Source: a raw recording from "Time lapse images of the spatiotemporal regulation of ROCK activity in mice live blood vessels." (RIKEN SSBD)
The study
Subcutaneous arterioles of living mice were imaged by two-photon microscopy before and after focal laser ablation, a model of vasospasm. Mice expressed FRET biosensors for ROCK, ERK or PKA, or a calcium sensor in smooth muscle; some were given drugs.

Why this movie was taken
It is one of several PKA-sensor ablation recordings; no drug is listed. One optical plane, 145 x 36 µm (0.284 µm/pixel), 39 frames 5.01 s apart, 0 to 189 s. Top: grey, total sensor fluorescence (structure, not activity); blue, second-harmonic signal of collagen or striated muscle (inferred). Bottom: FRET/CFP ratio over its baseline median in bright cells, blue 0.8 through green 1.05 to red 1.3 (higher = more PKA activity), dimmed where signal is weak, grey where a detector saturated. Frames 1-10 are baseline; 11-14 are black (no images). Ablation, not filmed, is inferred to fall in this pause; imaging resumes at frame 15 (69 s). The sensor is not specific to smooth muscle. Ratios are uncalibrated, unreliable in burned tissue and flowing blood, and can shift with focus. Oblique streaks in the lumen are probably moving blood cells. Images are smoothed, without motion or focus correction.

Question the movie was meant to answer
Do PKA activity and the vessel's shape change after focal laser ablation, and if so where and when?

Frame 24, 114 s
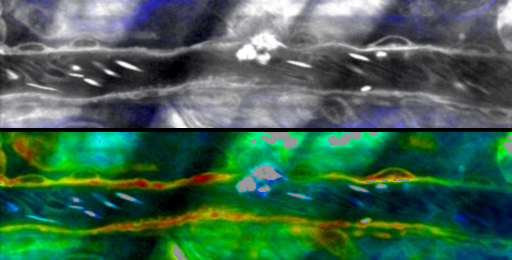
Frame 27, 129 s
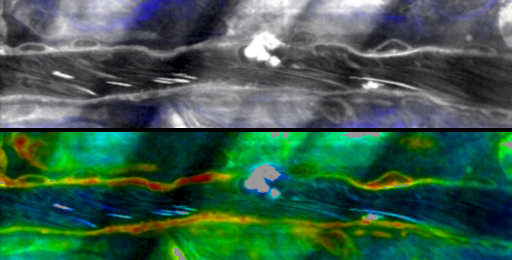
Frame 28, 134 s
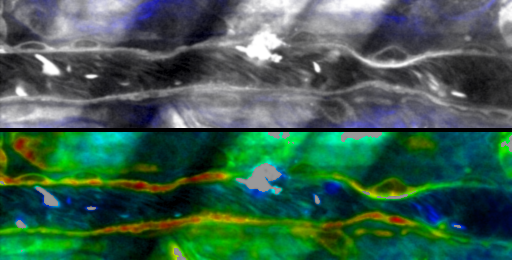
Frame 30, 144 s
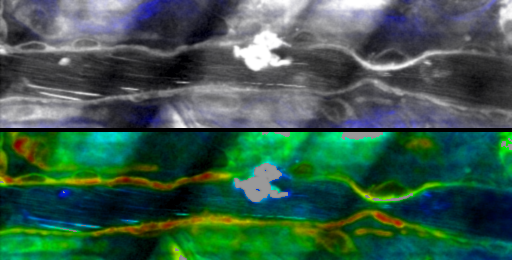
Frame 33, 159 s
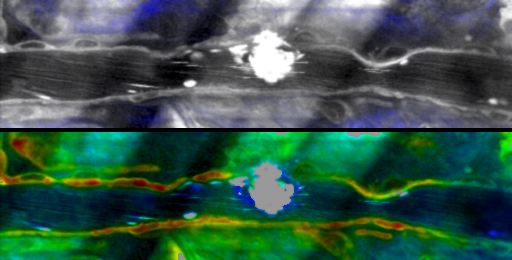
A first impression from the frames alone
A delayed, self-contained second spasm after general dilation. Frames: after the vessel reopens to about 11 µm, one short segment notches from about 119 s, clamps in one 5 s step at 134 s, holds near 4 µm for about 20 s and releases by 174 s. The former slit segment stays near 12-13 µm. The contraction does not visibly spread, unlike the first response. Inference: a small group of mural cells acts as a sphincter-like unit, responding to a local stimulus or a local calcium event with little coupling to neighbours. The change in spread suggests that electrical coupling was lost or that the second trigger was purely local.

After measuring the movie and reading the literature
Short arteriole stretch clamps again after spasm eases
In one of four recordings of laser-burned mouse arterioles, one 13-19 µm stretch about 30 µm from the burn reopened after the first spasm, squeezed down again by itself for about 20 s and then largely reopened; the cause was not tested.

This rests on one event in one of four recordings, and its cause cannot be tested in these data.

After the burn this small arteriole narrowed along the visible field, then reopened. At a site about 31 µm from the burn the walls were 15 µm apart before injury and 12.8 µm at 104-109 s. From 114 s they crept together to 9.7 µm at 129 s, closed to 5.7 µm in one 5 s frame, stayed near 4.5-5.7 µm for 20 s, and were back to 11.6 µm at 174 s. The affected length was 13-19 µm. Nearby segments and the vessel just across the burn stayed open. The first reader's observation is right, with slightly earlier onset and a wider reopening than 11 µm.

Imaging is unlikely to have produced it. Both walls moved inward (about 5 and 3 µm) and stayed sharp, and the tissue did not shift or change appearance at the step. Smoothing and contrast act on the whole frame alike. One plane cannot wholly exclude local bending.

The length suggests that a few wrapped muscle cells contracted; that is inference. "Sphincter-like" is fair as description. Lost electrical coupling is not supported: local stimulation of healthy arterioles gives constrictions confined to tens of microns, and brief potassium pulses stay local in isolated arteries.

The first reader missed a candidate trigger. A bright oval, perhaps a platelet but unstained, sat at the coming narrowest point in all seven frames from 94 to 124 s, was joined by others at 129 s, and was gone when the wall closed. Much counts against it. A random position would match about 7% of the time and I noticed the match afterwards. The opposite wall dented first. Particles resting on the wall left of the burn and in another recording, though usually more briefly, produced no clamp. The clamp released while the main thrombus nearly tripled. Faster flow also returned one frame before the clamp, and spontaneous calcium spikes are known after loss of nitric oxide. I put the platelet reading at 30%, barely ahead of a spontaneous contraction at 28%.

None of the three other PKA ablation movies shows a delayed local clamp, though their walls are less well in plane. The PKA ratio dip of about 6% in the upper wall alone is too one-sided to interpret.

The source paper was not found. The nearest known result is light-evoked focal constriction of mouse arterioles. What remains new is an unprovoked, delayed one filmed after injury: a real, single, well-resolved case of a known kind.

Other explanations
1. Spontaneous calcium-spike contraction of a few excitable muscle cells after endothelial or nitric-oxide loss, about 28%. For: abrupt step, about 20 s plateau, near-full release. Against: no calcium signal, single event, endothelial damage 31 µm away not shown.
2. Myogenic or flow-triggered response, about 17%. For: slow-flow cell outlines in frames 22, 23, 25, 26 and faster-flow streaks at 27, one frame before the clamp. Against: denting starts at 114 s, earlier; pressure should act on the whole segment; flow slows again in 28.
3. Residual first spasm, uneven vasomotion or a second laser-touched spot, about 15%. For: ablation unseen; tone is uneven elsewhere (x=165). Against: this stretch had reopened to 12.8 µm and shows no burn mark.
4. Out-of-plane bending or focus change, about 7%. For: one plane, lower wall moves less, ratio dip one-sided. Against: both walls converge and stay sharp, tissue does not shift, neighbours unchanged.
5. Lost gap-junction coupling (first reader), about 3% as the specific cause: untested here and not needed, since brief local stimuli stay local in coupled vessels.

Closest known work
Nearest: PMC9481242 (opened): two-photon optogenetic depolarisation of mural cells in mouse arterioles gives fast reversible constrictions confined to about 25-75 µm. Same: focal, fast, reversible. Left as new: an unprovoked, delayed one after injury-induced spasm, filmed in a skin arteriole with a thrombus nearby.
PMC6169741 (opened): 1 s KCl gives a local rise and small constriction in rat mesenteric arteries, longer pulses spread; an uncoupler stops spontaneous spread. Isolated artery.
PMC7418934 (opened): loss of nitric oxide enables calcium spikes with vasospasm. Ex vivo, drug-evoked.
PMC8395146 (opened): pearl-string and bottleneck spasms of pial arterioles 3 h after haemorrhage; no seconds-scale event in passages read.
PMC4188025 (opened): spontaneous constrictions in awake mouse ear arterioles, uniform along the wall, rare under anaesthesia.
PMC12634987 (opened): precapillary sphincters at brain branch points; no branch visible here.
PMC7383902 (opened): review citing ERK/PKA FRET in platelets during thrombosis; no wall event in passages read.

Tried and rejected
First wall trace locked onto lumen streaks; redone with band limits. Frames 15-19 at the site, burn-adjacent values and the frame 34 lower-wall ratio (trace caught a streak) discarded. Stage shift and abrupt focus change not supported. Thrombus size as the driver rejected: area rises while the notch releases. Bulging neighbours rejected: they change by about 1 µm or less.
Repeat in three other movies sought, not found. Added on re-check: search for all bright spots lasting 3 or more frames (28 tracks in the main movie, mostly wall, tissue or thrombus spots, not classified automatically; the other4 list was cut off) and view of the segment left of the burn. Wall-resting particles there did not produce a clamp, which lowered the platelet reading from 40% to 30% and the novel case from 0.25 to 0.18.
Processing: smoothing, gamma and the fixed contrast affect both walls and neighbours alike and cannot make a local 8 µm closure and reopening; no averaging or projection over planes is described. A single optical plane is the remaining limit.

